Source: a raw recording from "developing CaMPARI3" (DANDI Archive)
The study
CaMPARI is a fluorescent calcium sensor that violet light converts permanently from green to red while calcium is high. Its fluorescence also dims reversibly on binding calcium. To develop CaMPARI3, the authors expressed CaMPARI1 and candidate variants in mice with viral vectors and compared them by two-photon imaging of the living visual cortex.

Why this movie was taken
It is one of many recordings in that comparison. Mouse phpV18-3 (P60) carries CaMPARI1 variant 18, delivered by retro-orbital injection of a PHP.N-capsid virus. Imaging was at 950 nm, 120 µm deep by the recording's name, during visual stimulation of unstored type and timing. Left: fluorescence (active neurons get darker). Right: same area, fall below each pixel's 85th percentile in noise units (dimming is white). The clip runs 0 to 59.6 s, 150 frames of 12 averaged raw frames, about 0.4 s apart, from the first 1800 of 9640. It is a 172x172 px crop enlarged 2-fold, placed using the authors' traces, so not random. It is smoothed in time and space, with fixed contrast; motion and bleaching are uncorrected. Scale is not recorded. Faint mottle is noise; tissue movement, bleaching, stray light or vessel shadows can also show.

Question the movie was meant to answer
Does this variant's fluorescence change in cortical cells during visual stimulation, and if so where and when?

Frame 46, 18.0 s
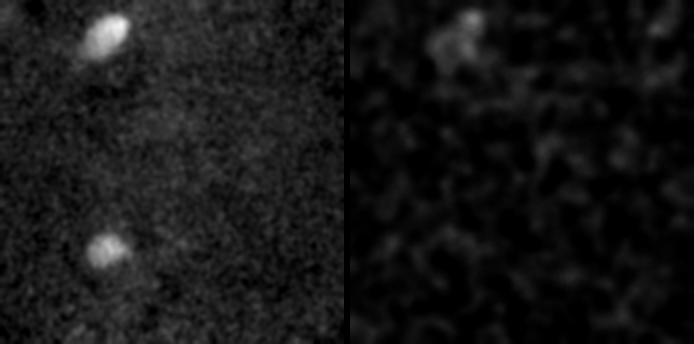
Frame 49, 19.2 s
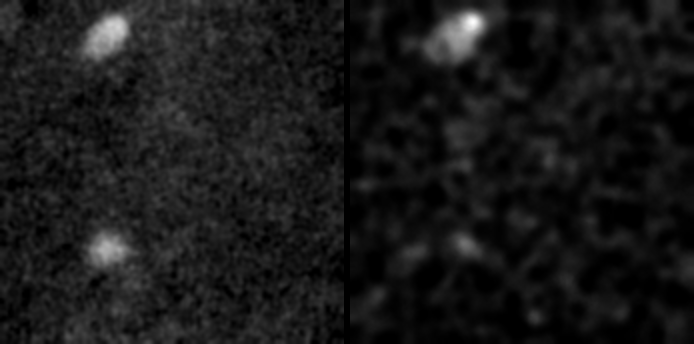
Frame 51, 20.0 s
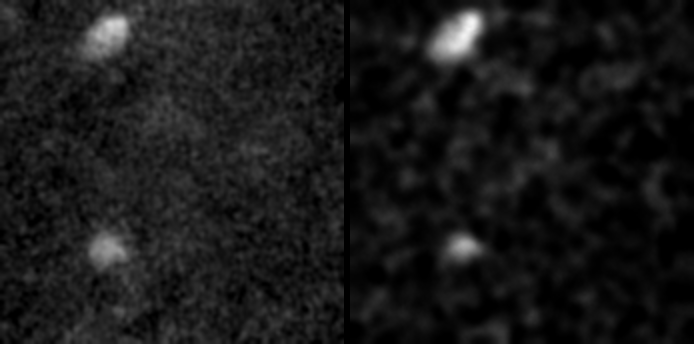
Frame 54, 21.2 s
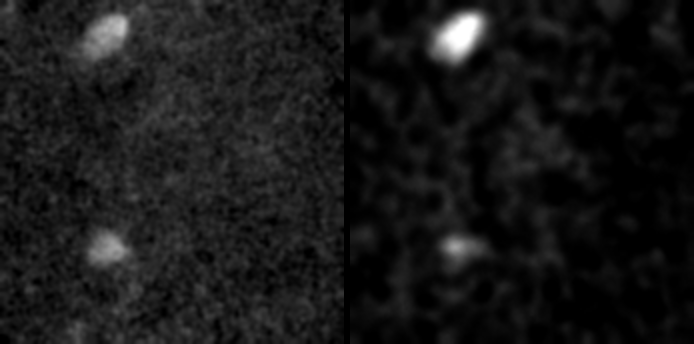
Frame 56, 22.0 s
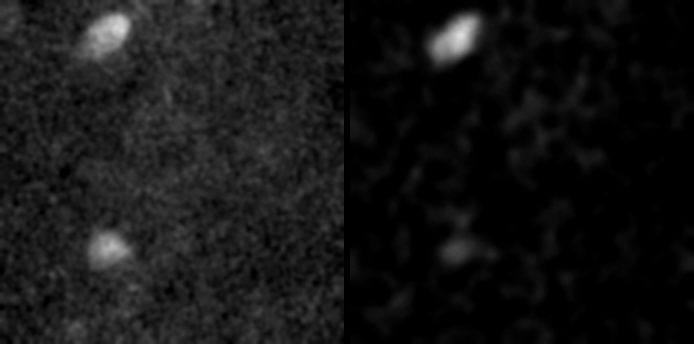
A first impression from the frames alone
Joint soma-filling dimming in two neurons, outlasting the neuropil dip and ending at different times. Seen: both somata darken from about 17.6 s. By the notes' readings the compact cell reaches about 30% below its upper level at 20.4 s, and the elongated cell about 41% at 20.8 s. Dimming fills each soma and reverses in place. The neuropil is dimmest near 19.6 s and brightens while both somata are still darkening. The compact cell has lost most of its dimming by 23.6 s, when the elongated one still holds a strong patch. Established: CaMPARI fluorescence falls reversibly on calcium binding. Inference: common input recruited both neurons, with more or longer spiking in the elongated cell. A uniform light loss or bleaching does not predict this order. A depth shift is not fully excluded.

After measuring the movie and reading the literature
One neuron dims beyond a field-wide dip
Two mouse visual-cortex cells carrying a sensor that darkens with calcium darken together once in a minute, but much of that change is shared by the whole field; only the elongated cell clearly darkens further and stays dark longer, as expected if its own calcium rose, while the second cell's extra darkening is small and uncertain.

What cannot be tested comes first: there is no inert label, depth stack or stimulus log, and the rest of the raw recording was not available. Cause is therefore inferred, from 1 event and 2 cells.

The darkening described is there. In raw units the elongated cell is lowest at 20.8 s, the compact cell at 20.4 s and the neuropil at 19.6 s; half-recovery comes at 24.0, 22.4 and 21.6 s. The order and the different ending times stand.

What changes is how much belongs to the cells. The neuropil's fall looks tiny because it sits close to an unknown detector offset. If that offset is 170-180 raw units, the neuropil loses 19-25%, the compact cell 24-26% and the elongated cell 33-35%. The neuropil dip is nearly equal in all four quadrants, and cells and neuropil rise and fall together all minute. Much of the 'joint' dimming is field-wide: neuropil calcium, known to be coherent over such distances in V1, blood absorption, or slight movement, since sub-pixel shifts track neuropil brightness.

After dividing by the neuropil, the elongated cell still drops by about 0.2 log units at 5 of 5 offsets, well beyond anything outside the event. The compact cell's excess passes at only 3 of 5. The cells diverge at 23.2 s at 5 of 5. Registration and removing saturated pixels do not change this. Only 1 of 10 field-wide dips carries the large excess.

The elongated cell's excess looks like calcium: it fills the soma evenly, nearly keeps its shape and reverses in place. In other movies 5-6 of 13 measured somata, in 3 of 5 movies, dip beyond their neuropil; in 2 of these a single soma does so while the others measured do not.

Common input is not supported as written: the residuals also correlate outside the event, and stimulus timing was not stored. 'More or longer spiking' fits the elongated cell but is not measured.

Processing cannot easily have made the effect. Averaging 12 raw frames and 0.4 s smoothing are too short to delay one cell by 2.4 s and act on all pixels alike. The excerpt was, however, chosen to include a clear dip, so the presence of a large event says nothing about its frequency, and clipping of bright pixels could only understate the fall.

The source paper was not found. Reversible dimming of CaMPARI1 neurons in V1 at 950 nm is already published (PMC9871923). This is an ordinary case of it over a common fluctuation.

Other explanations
1. Wholly common light loss or blood absorption. For: neuropil and both somata move together with no lag outside the event; at offset 180 C's dip (26%) nearly equals neuropil's (25%). Against: E goes deeper at 5 of 5 offsets and half-recovers 2.4 s after neuropil. About 5% as sole cause; about 45% as essentially all of C's dip.
2. Axial (depth) shift. For: sub-pixel shifts accompany the dips, bright somata on dim surroundings are the vulnerable case, residuals of the two cells correlate, and shape correlation falls slightly. Against: nearly constant shape, even edge-to-core loss, E still dim at 23.2 s when lateral shift is near zero and C is mostly back. About 12% for E; cannot be excluded without a depth stack.
3. Neuropil signal leaking into the somata. For: strong correlation. Against: an 8-unit neuropil fall cannot give a 66-unit fall in E. Under 3% for E.
4. Bleaching. Against: reversible, and brighter late in the clip. Under 1%.

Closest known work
Nearest: PMC9871923 (opened, passages), CaMPARI1 vs CaMPARI2: same 950 nm recording in mouse V1; reports reversible green dimming of some neurons during gratings, with example traces by the Figure 4A caption. Differs: known stimulus times and tuned-cell statistics; the passages read do not treat paired dips or duration relative to neuropil. What is left as new is only this one pair's timing, in CaMPARI1 variant 18.
PMC6202339 (opened, passages), CaMPARI2: same 950 nm V1 grating recordings, neuropil correction r = 0.6, which supports the need for correction here.
PMC12119086 (opened, passages): GFP neurons show apparent two-photon responses from blood absorption, about 1% in the population at running onset, and rare larger ones from tissue movement; same confound, typically much smaller than here.
PMC5519560 (opened, passages): V1 neuropil calcium is coherent to at least 200 um while cell-to-cell correlation is low; fits the field-wide component, but in OGB and GCaMP6s.
PMC10570384 (opened, passages): CaMPARI in freely moving mice; no matching dynamic result seen.

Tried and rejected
Regressing each soma on neuropil from non-event frames: the gain changes with window (E slope 3.2 quiet, 4.0 late, 6.0 event), so ranges over offsets are given. Allowing a fitted gain instead of 1 makes C's excess larger (-0.10 to -0.17), but the gain itself is uncertain. Two offset estimates disagreed (111, 169). Neuropil fine-structure correlation as a focus measure fell to .60 from .62-.64, similar to .59 at 30.0 s and .61 at 13.2 s; it also tracks brightness, so it does not decide. The z-scores of a check ignore autocorrelation and were not used. Soma second moments shrink in the dip, but use a fixed threshold and so follow brightness.

